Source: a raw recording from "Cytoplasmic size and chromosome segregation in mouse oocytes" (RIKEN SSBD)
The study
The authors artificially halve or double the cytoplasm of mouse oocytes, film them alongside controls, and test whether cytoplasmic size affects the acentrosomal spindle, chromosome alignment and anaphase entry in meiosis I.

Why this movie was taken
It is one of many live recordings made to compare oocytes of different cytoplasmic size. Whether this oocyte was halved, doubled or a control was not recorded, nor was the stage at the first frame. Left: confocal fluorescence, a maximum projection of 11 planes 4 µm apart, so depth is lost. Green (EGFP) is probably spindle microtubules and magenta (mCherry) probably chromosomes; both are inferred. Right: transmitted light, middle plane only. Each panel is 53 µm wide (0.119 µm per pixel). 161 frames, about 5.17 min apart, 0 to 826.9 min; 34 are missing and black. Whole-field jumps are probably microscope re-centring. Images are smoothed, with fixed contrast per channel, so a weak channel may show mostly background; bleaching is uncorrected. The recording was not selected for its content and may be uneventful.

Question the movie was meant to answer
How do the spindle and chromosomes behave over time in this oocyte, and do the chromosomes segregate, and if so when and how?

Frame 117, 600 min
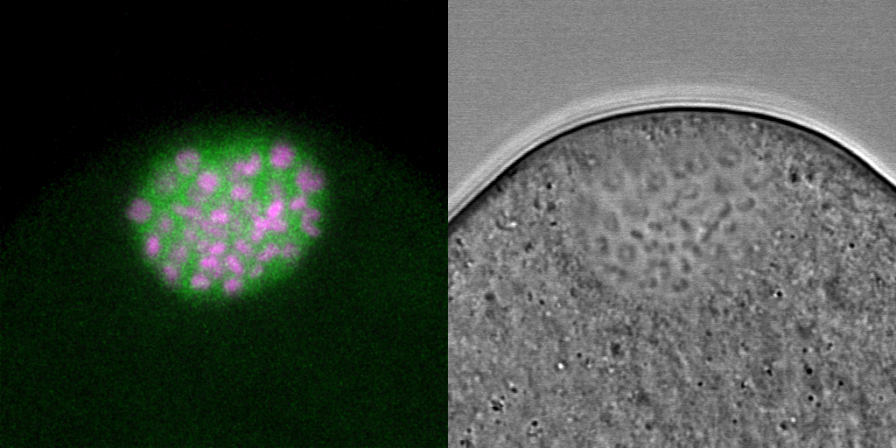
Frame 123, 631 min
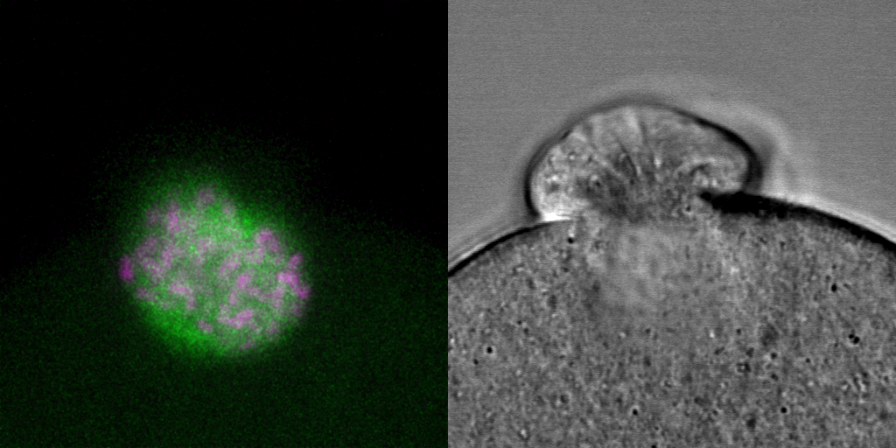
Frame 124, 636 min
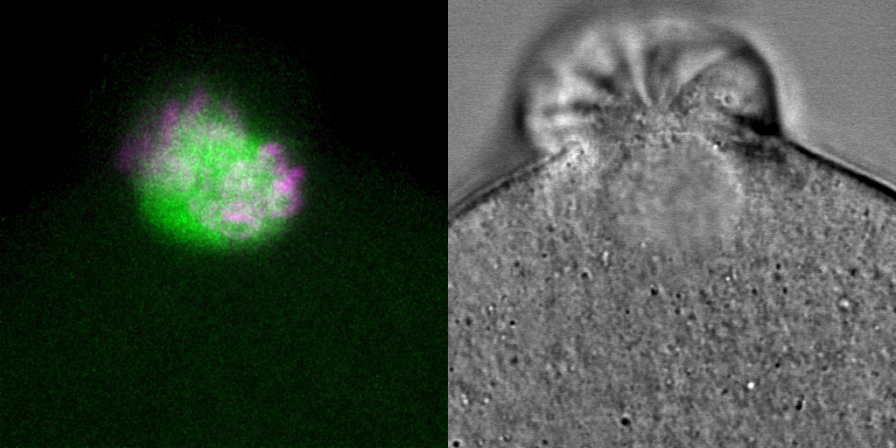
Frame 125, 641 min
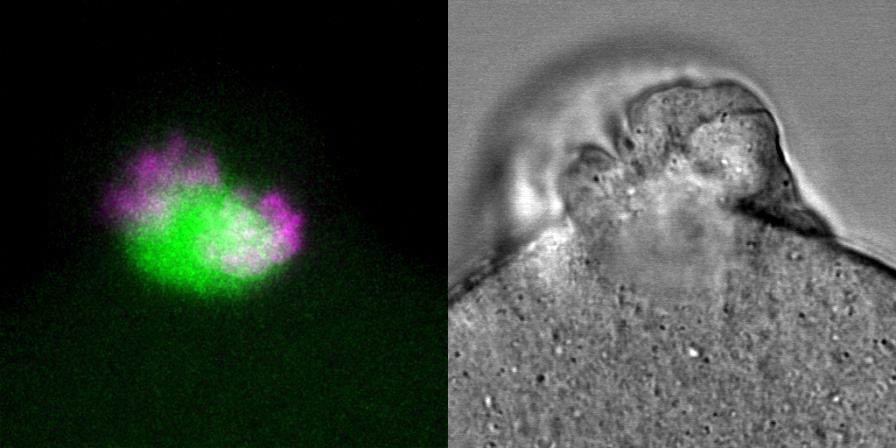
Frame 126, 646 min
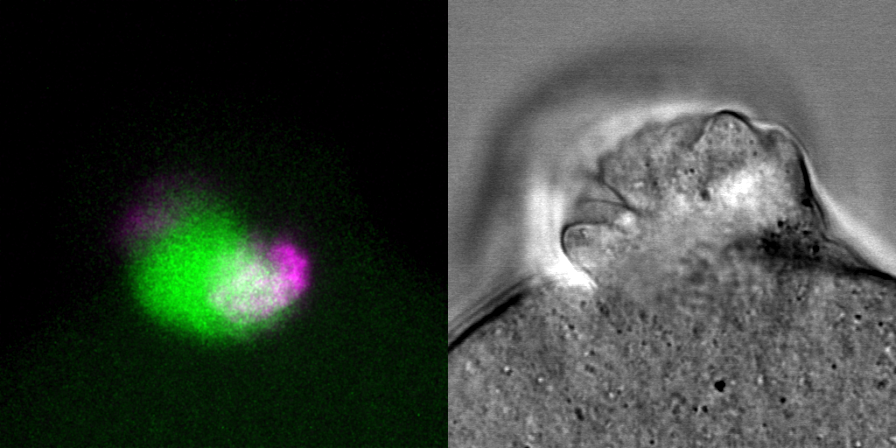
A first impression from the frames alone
Spindle probably lies tangential to the cortex at anaphase onset and swings perpendicular during anaphase. Seen: at 563-610 min the chromosomes form an oval end-on array, so the spindle axis probably runs along depth while the nearest visible cortex is in the image plane. By 636-641 min the two sets are offset obliquely and the EGFP-rich midzone bulges on the inner side, so the spindle looks bent. By 656-667 min the axis points out into the polar body. Established: mouse meiosis I spindles usually arrive at the cortex pole-first, whereas rotation after anaphase onset from a cortex-parallel position is typical of meiosis II. Inference: this broad spindle was not anchored by one pole and rotated only once anaphase had begun, which could also explain the wide protrusion.

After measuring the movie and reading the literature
Egg spindle lies sideways, then swings during division
In a mouse egg cell with two merged nuclei, the chromosome-separating spindle probably lay flat beneath the surface when the chromosomes began to part and pointed outwards 30 to 40 minutes later, and one of three sister recordings shows the same turn directly.

Two things could not be tested. There are no z-stacks, so the main oocyte's spindle angle is inferred from projections. Matching granules between frames to measure rolling gave only noise.

A mouse oocyte discards half its chromosomes into a small polar body, so its spindle must end pointing outwards. In meiosis I it usually arrives pole-first; in meiosis II it lies flat and turns after anaphase begins (passages). The first reader proposed that this meiosis I spindle behaved like a meiosis II one.

The main movie fits. From about 563 to 620 min the chromosomes are seen end-on, so the axis runs along depth, with the spindle centre 12-13 µm below the visible cortex. Projection could hide cortex touching a pole. I therefore compared the cytoplasmic outline of the projection with the mid-plane rim. It does not extend beyond (-1.2 µm), whereas in L17, visibly off the equator, it extends 3-5 µm. The nearby cortex is thus probably parallel to depth and the spindle tangential or strongly oblique. Anaphase starts at about 626 min. The two sets are oblique with the midzone on the inner side by 636-646 min, and by 656-667 min the axis points into the polar body. Rolling may add to this swing.

The other movies give mixed support. L29 shows it in-plane: 81-90° from the cortical normal in metaphase, about 70-75° in early anaphase with twin lobes and a cleft over the midzone, near-perpendicular some 15 min later. The axis itself turned only about 37° in the image, so the cell also moved around it. L17 has the twin lobes but was oblique, mostly 51-69° before onset. L15's starting angle (34-50° in a near-round outline) is undecided; its later bent spindle is compatible. So the count is one measured, one inferred, one compatible and one undecided, out of four.

The reader's link to a broad spindle is not supported. This cell has two nuclei that merge and 36-41 chromosome spots against 16-20 elsewhere, which probably explains its width; L29 reorients with a narrower spindle.

The abstract does not mention rotation; the full paper was not reached. The nearest opened paper, PMC6168559, notes an earlier report of parallel metaphase I spindles rotating after anaphase, finds most spindles perpendicular, and describes a non-perpendicular class with early furrowing. What remains new is small: twin lobes in meiosis I in two of four movies, and the probable turn in an oocyte with two complements. Cause is untested, and handling of the cells, unrecorded, may be responsible.

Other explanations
(a) In the main movie a pole is pressed against cortex above or below the imaged plane, so the spindle was already perpendicular. For: the axis is along depth and depth is lost. Against: the outline test (-1.2 µm, with L17 as the case it does detect), and the protrusion rises in the image plane beside the spindle. The test does not image the upper or lower cortex directly. About 12%.
(b) The whole oocyte rolls. For: the protrusion and outer set leave focus at frames 125-129; the rolling test failed; in L29 the cell moved relative to the image axis. Against: rigid rolling cannot change an axis-to-local-cortex angle, which did change in L29. As a full explanation about 8%; as a contributor to the apparent swing about 60%.
(c) The start is oblique, not tangential. L17 (51-69°) supports this for that oocyte. About 30% in the main movie; reorientation would still be needed.
(d) The broad spindle or two complements cause it. L29, with 16-18 counted spots and one nucleolus seen, does the same. About 10%.
(e) Handling (fusion, bisection, zona removal) makes side-on anaphase common. Treatment is unrecorded and was not tested; about 45% as a contributor.

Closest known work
PMC6168559 (opened at passages), the nearest: mouse MI. It says some findings (its reference 16, Elbaz 2010, not opened) suggest a metaphase I spindle parallel to the cortex that rotates 90° after anaphase, and finds this at odds with pole-first migration. Most of its oocytes start perpendicular, but it describes a non-perpendicular class (>10°) with midzone near the cortex (7.1 µm) and furrowing about 10 min earlier. Same: non-perpendicular MI anaphase and a furrow over the midzone (L29, L17). Left as new: the double-complement oocyte, and twin lobes in MI in 2 of 4 movies, which that paper describes for MII.
PMC3179692 (opened at passages): in MII, cap protrusion and a unilateral midzone furrow help rotate the spindle. Same geometry, different division.
PMC8448345 (opened at passages): MII symmetry breaking by furrow ingression and chromosome attraction; different division.
PMC7341875 (opened at passages): MI anaphase spindle speed and protrusion, in spindles kept in the horizontal plane; rotation not measured.

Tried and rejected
My earlier draft said 3 of 3 other movies repeat and that this may be the usual route; narrowed because L15's start is unmeasured and L17 is oblique. Rejected: two-cluster separation before frame 124 in the main movie (overlap) and at frame 127 (outer set out of range); circle-fit angles that picked the wrong pair or neighbour (L17 frames 108, 114; L15 frames 92-94). The L29 fit of 49° at frame 109, after 33° at 108, breaks the monotonic trend but uses a neighbour-contaminated circle. Granule matching for rolling gave no signal. The link from broad spindle to rotation was dropped because L29 reorients with a narrower spindle.

